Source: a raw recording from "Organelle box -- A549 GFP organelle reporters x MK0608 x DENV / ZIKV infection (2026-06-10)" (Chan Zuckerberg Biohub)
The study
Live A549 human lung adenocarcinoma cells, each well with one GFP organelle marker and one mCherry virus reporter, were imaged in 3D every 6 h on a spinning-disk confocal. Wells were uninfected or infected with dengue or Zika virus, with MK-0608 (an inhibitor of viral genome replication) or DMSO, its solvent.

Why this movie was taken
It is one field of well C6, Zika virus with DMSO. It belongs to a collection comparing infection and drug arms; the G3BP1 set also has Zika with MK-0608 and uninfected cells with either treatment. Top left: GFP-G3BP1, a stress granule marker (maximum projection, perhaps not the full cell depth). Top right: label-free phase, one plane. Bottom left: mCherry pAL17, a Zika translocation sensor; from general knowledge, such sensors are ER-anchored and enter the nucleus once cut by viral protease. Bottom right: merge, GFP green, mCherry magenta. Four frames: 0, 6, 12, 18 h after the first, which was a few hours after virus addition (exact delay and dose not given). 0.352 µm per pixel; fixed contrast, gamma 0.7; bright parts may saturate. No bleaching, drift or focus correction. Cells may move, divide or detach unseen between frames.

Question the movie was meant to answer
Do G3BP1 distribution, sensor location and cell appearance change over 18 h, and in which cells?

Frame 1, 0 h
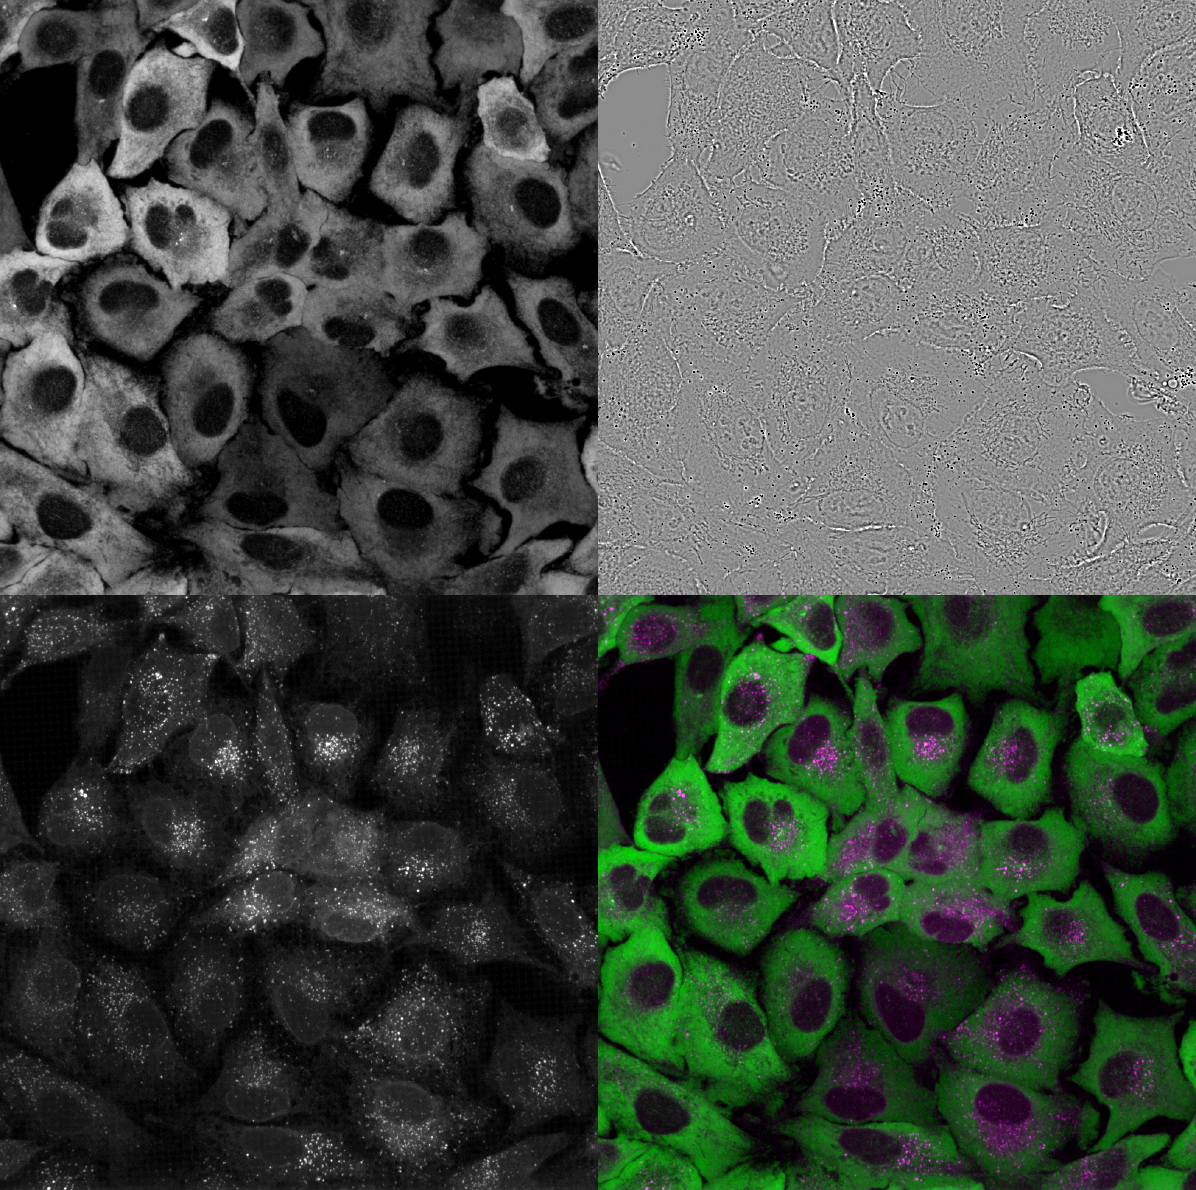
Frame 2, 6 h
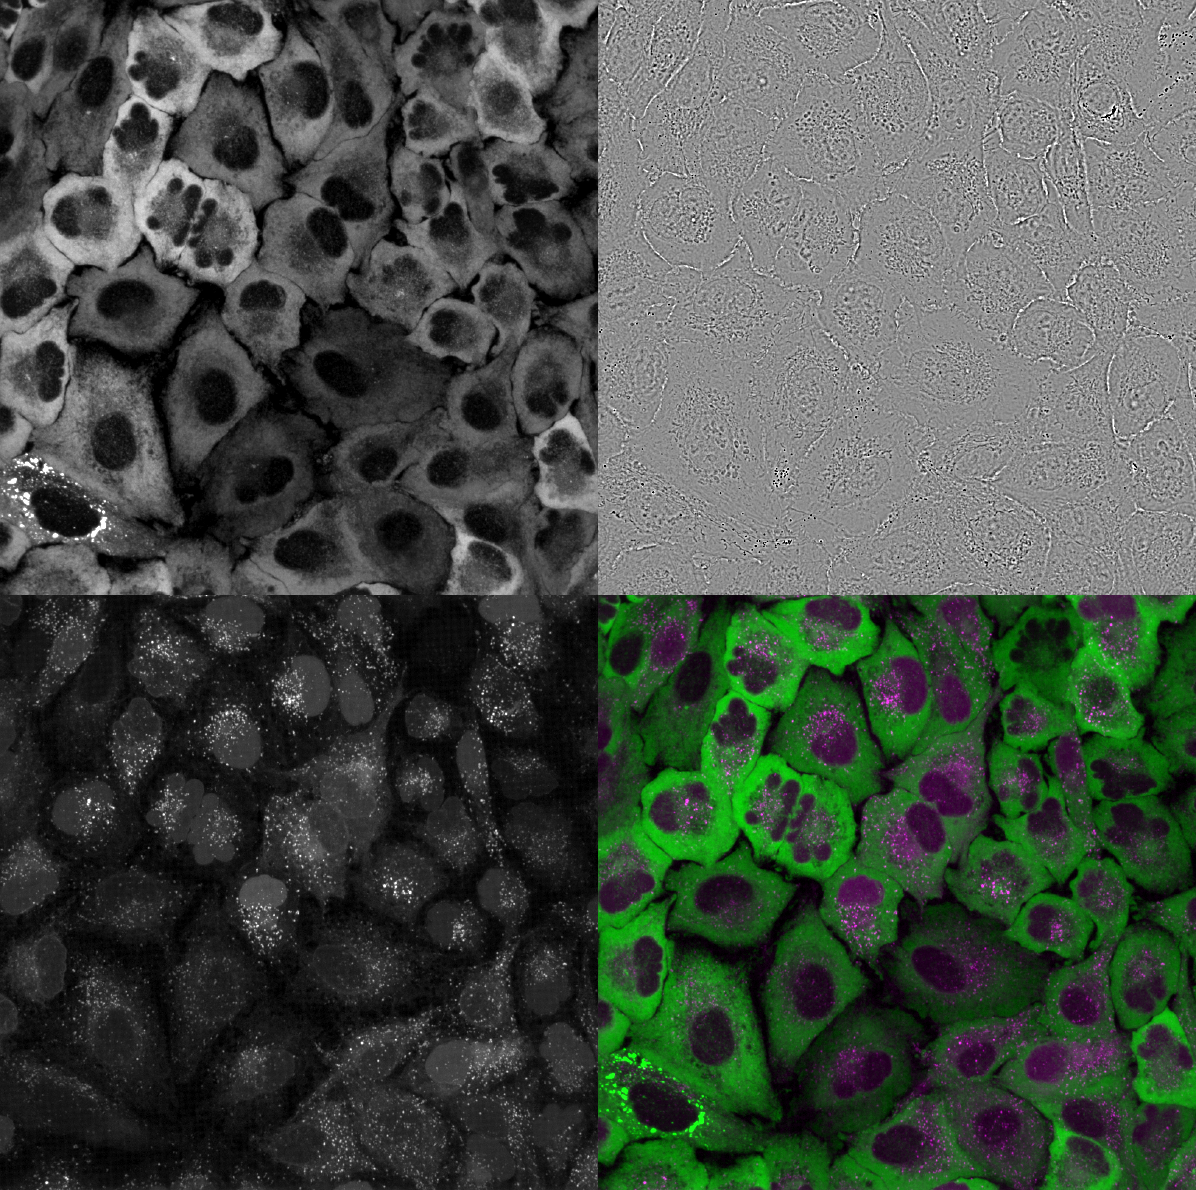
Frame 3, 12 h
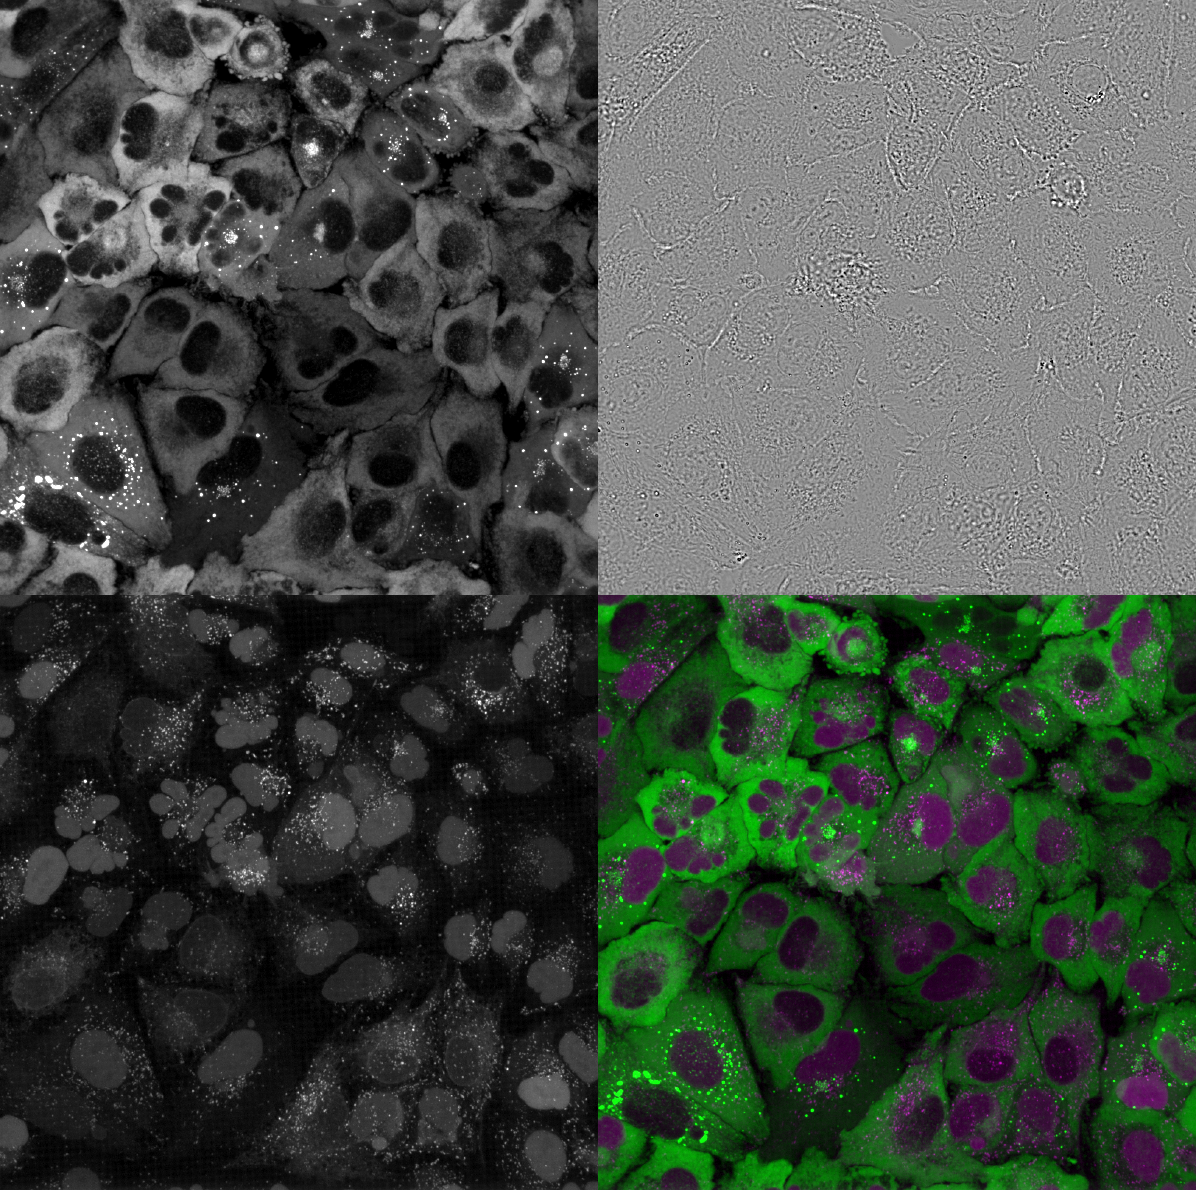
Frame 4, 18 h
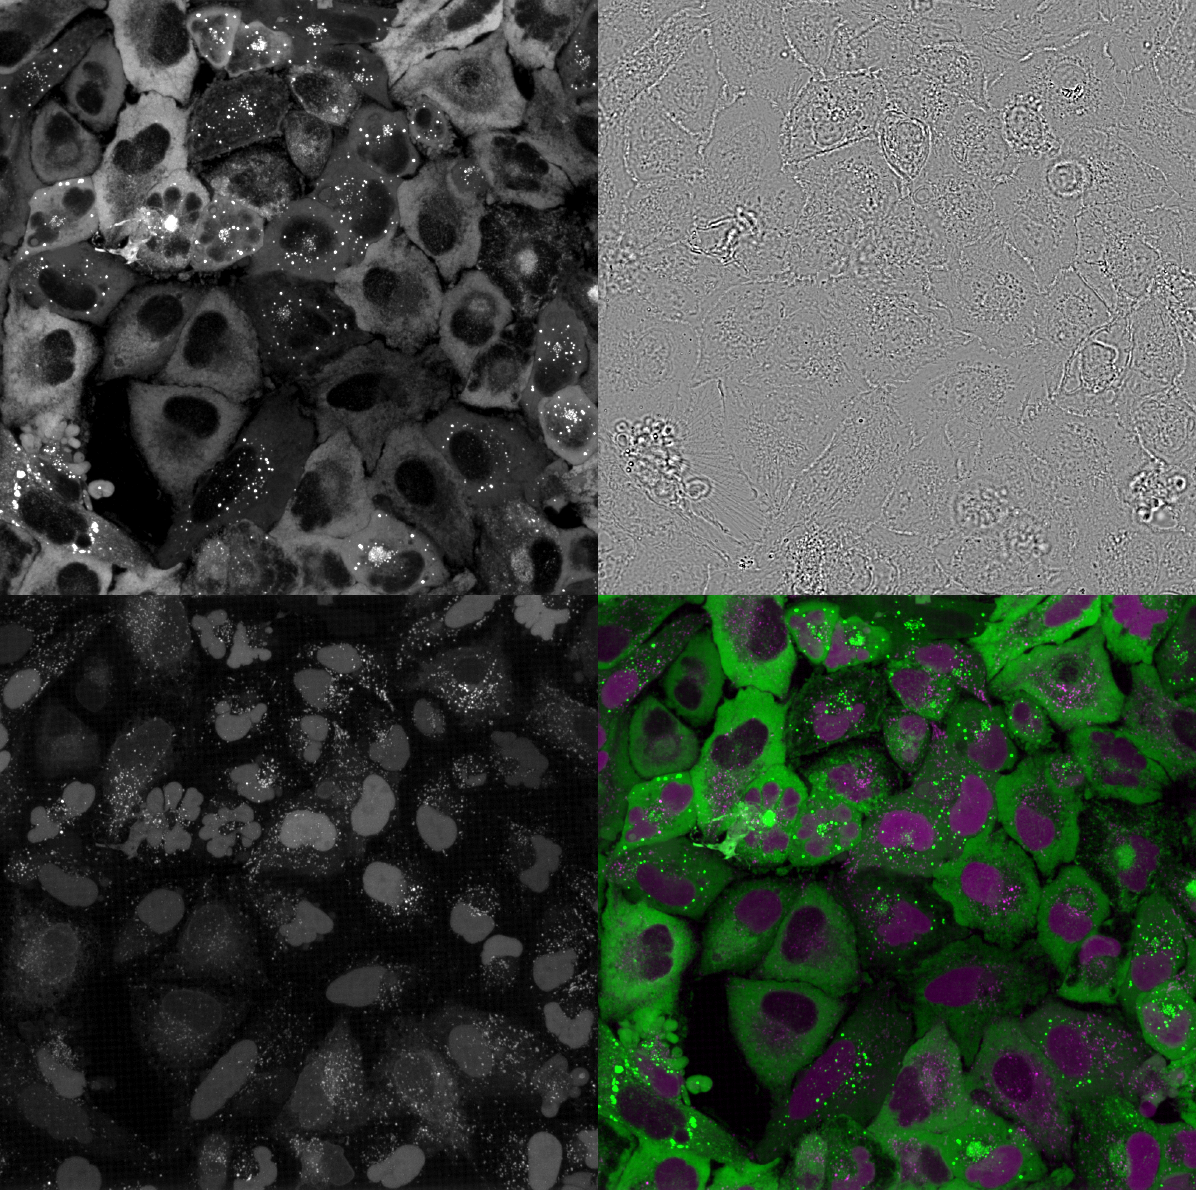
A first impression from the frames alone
G3BP1 condenses before detectable sensor activation in one cell, which outlives its later-responding neighbour. Seen: at 6 h only this cell has large irregular G3BP1 clumps, and its nucleus shows no mCherry rise. At 12 h it has fewer, larger clumps, and its nucleus becomes dimly sensor-positive only at 12-18 h. Its neighbour is diffuse at 6 h, has many rounder foci around an mCherry-filled nucleus at 12 h, and has collapsed into blebs by 18 h. Known: irregular stress granules and small round RNase L bodies can both contain G3BP1. Inference: the edge cell reverses the usual order. It may have sensed viral RNA early and slowed viral translation, so that protease stayed low and the cell survived. Low sensor expression or an unrelated stress could look the same. The adjacency also allows a local signal or cell-to-cell spread, but one pair cannot show that.

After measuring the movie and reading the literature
One Zika-exposed cell clumps before its sensor shifts
In one of six clearly measurable Zika-exposed cells that had G3BP1 clumps at 6 h, the clumps came before any readable move of the virus sensor into the nucleus, but nothing in the images shows that this cell held back the virus or was protected.

The tests that would settle the proposed protection (NS3, phospho-eIF2alpha, a death reporter, frequent sampling) cannot be run on these data, and the order does not recur in the five comparable cells of the sister fields. With that said first:

A cell that senses viral RNA can arrest translation, and stalled messenger RNA then gathers with G3BP1 into stress granules. The clumps in the edge cell are real. It is diffuse at 0 h and at 6 h carries 42 bright objects, up to 17 µm² and often irregular. They fall to 19 and then 15 while their total area halves; the largest does not grow.

The order is also real at the resolution available. At 6 h its sensor is no stronger in the nucleus than around it (0.86-1.09). Five other clear granule cells at 6 h already read 2.3-3.7. So 1 of 6 has granules first, and the usual pattern is sensor with or before granules. At 12 h, 37 of 40 granule-scored nuclei were above 1.5 in an automatic count that includes some false detections.

By 12 h the edge cell reaches 1.81 and its neighbour 3.15. Both shift within the same interval, the edge cell less. Weak starting sensor helps to explain its dimness, since it was low at 0 h (rank 15 of 125), but not fully: the neighbour and C6_11b started with similar amounts and shifted clearly. I infer translation arrest that also cut sensor synthesis. If so, a dim nucleus cannot show low protease. Stress unrelated to replication is the next rival: one cell in the MK-0608 field had coarse granules at 12 h without a clear shift, lost them by 18 h and was then sensor-positive. No clear case appeared in the one uninfected field.

Survival is not special evidence. The neighbour blebbed, but at least three early-granule cells with sensor shifts also remained at 18 h.

The parts are known: 10% of Zika-infected A549 cells have stress granules at 24 h, RNase L bodies are smaller, and RNase L can shrink granules. The PKR response peaks late and is reported to enhance Zika replication. I found no live timing of granules against a protease sensor, and the dataset has no paper. Left as new is one cell, with 6 h sampling and no marker of infection at the decisive frame.

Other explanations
1. As the first reader proposed, early sensing also slowed virus, kept protease low and saved the cell (~13%). For: granules precede the shift, and the shift is smaller than the neighbour's (1.81 against 3.15). Against: the shift occurs in the same 6 h interval; survival is one pair, and C6_7a, C6_11a and C6_11b also remain at 18 h despite early sensor shifts; published work reports that the PKR response enhances Zika replication. NS3 staining and matched death timing are the missing tests and cannot be run here.
2. Stress unrelated to viral replication, infection later (~20%). For: the MK-0608 cell has coarse granules at 12 h without clear shift and has lost them at 18 h, when its ratio is 2.8-3.1. Against: that well is infected too; none in the one uninfected field.
3. Merely weak sensor (~17%). For: only 14 of 125 nuclei at 0 h had less sensor around them. Against: C6_11b and the neighbour, above.
4. Local signal or spread from its neighbour (<5%): one pair, no test.
5. Imaging artefact (<3%): clumps follow the cell through three frames.
Separate question: stress granules here, RNase L bodies next door. Shape fits, but shape is the only evidence.

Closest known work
Nearest: PMC10830107 (opened, passages): fixed A549; 10% of Zika-infected cells contained stress granules at 24 h, nearly all p-eIF2alpha positive. Same: cell line, virus, minority response. Left as new: one live cell with granules before a protease-sensor shift.
PMC7008361 (opened, passages): live imaging after poly(I:C); RNase L bodies smaller than stress granules, and RNase L shrinks preformed granules. Same: shapes, shrinking. Differs: no virus or sensor.
PMC6613768 (opened, passages): fixed Huh7, about 10% of Zika-infected cells with TIA-1 foci; mock below 10%.
PMC10653888 (opened, passages; abstract): A549, p-eIF2alpha PKR-dependent, after 12 h, peak 24 h; ISR enhances replication. No live granule timing.
PMC9640912 (opened, passages): ER-anchored protease-cut nuclear reporter, dengue in U2OS, shift from about 8 h; no granules.
PMC11234502 (opened, passages): review; flaviviruses can elicit both granule kinds.
PMC7307175 (opened): my search words gave no match, so nothing is drawn from it.

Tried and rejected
My first draft said the sensor was simply weak and shifted on the neighbour's schedule. A check went against it: the neighbour and C6_11b started with similar sensor and shifted far more. The draft also matched a patch ratio (2.69) to a field median from rings; the methods differ, so this is dropped. C6_7a, called unreadable from patches, reads 1.0-1.4 at 0 h and 2.3-2.5 at 6 h with one method.

A top-hat granule detector marked cell borders. The compact-peak detector still flags textured bright cells, so a check cropped all 24 clusters at 6 h in the infected fields; most were false. Uninfected and MK-0608 clusters were not cropped. At 6 h only 4 of 8 granule-scored nuclei exceed ratio 1.5, partly false detections. Uninfected nuclei exceed 1.5 without granules in 12 of 143, a false-positive rate; the uninfected line in a check is empty through a label error. Automatic nuclei include split lobed nuclei. Dim nuclei are not typical of granule cells: medians 134 (n=42) with and 100 (n=17) without granules at 18 h.

Projection: the GFP maximum projection can merge clumps from different depths and inflate their area, and nuclear readings may include cytoplasm above or below. It could blur a small shift, but it cannot easily make clumps that persist in one cell. Six-hour sampling could hide the true order by several hours.

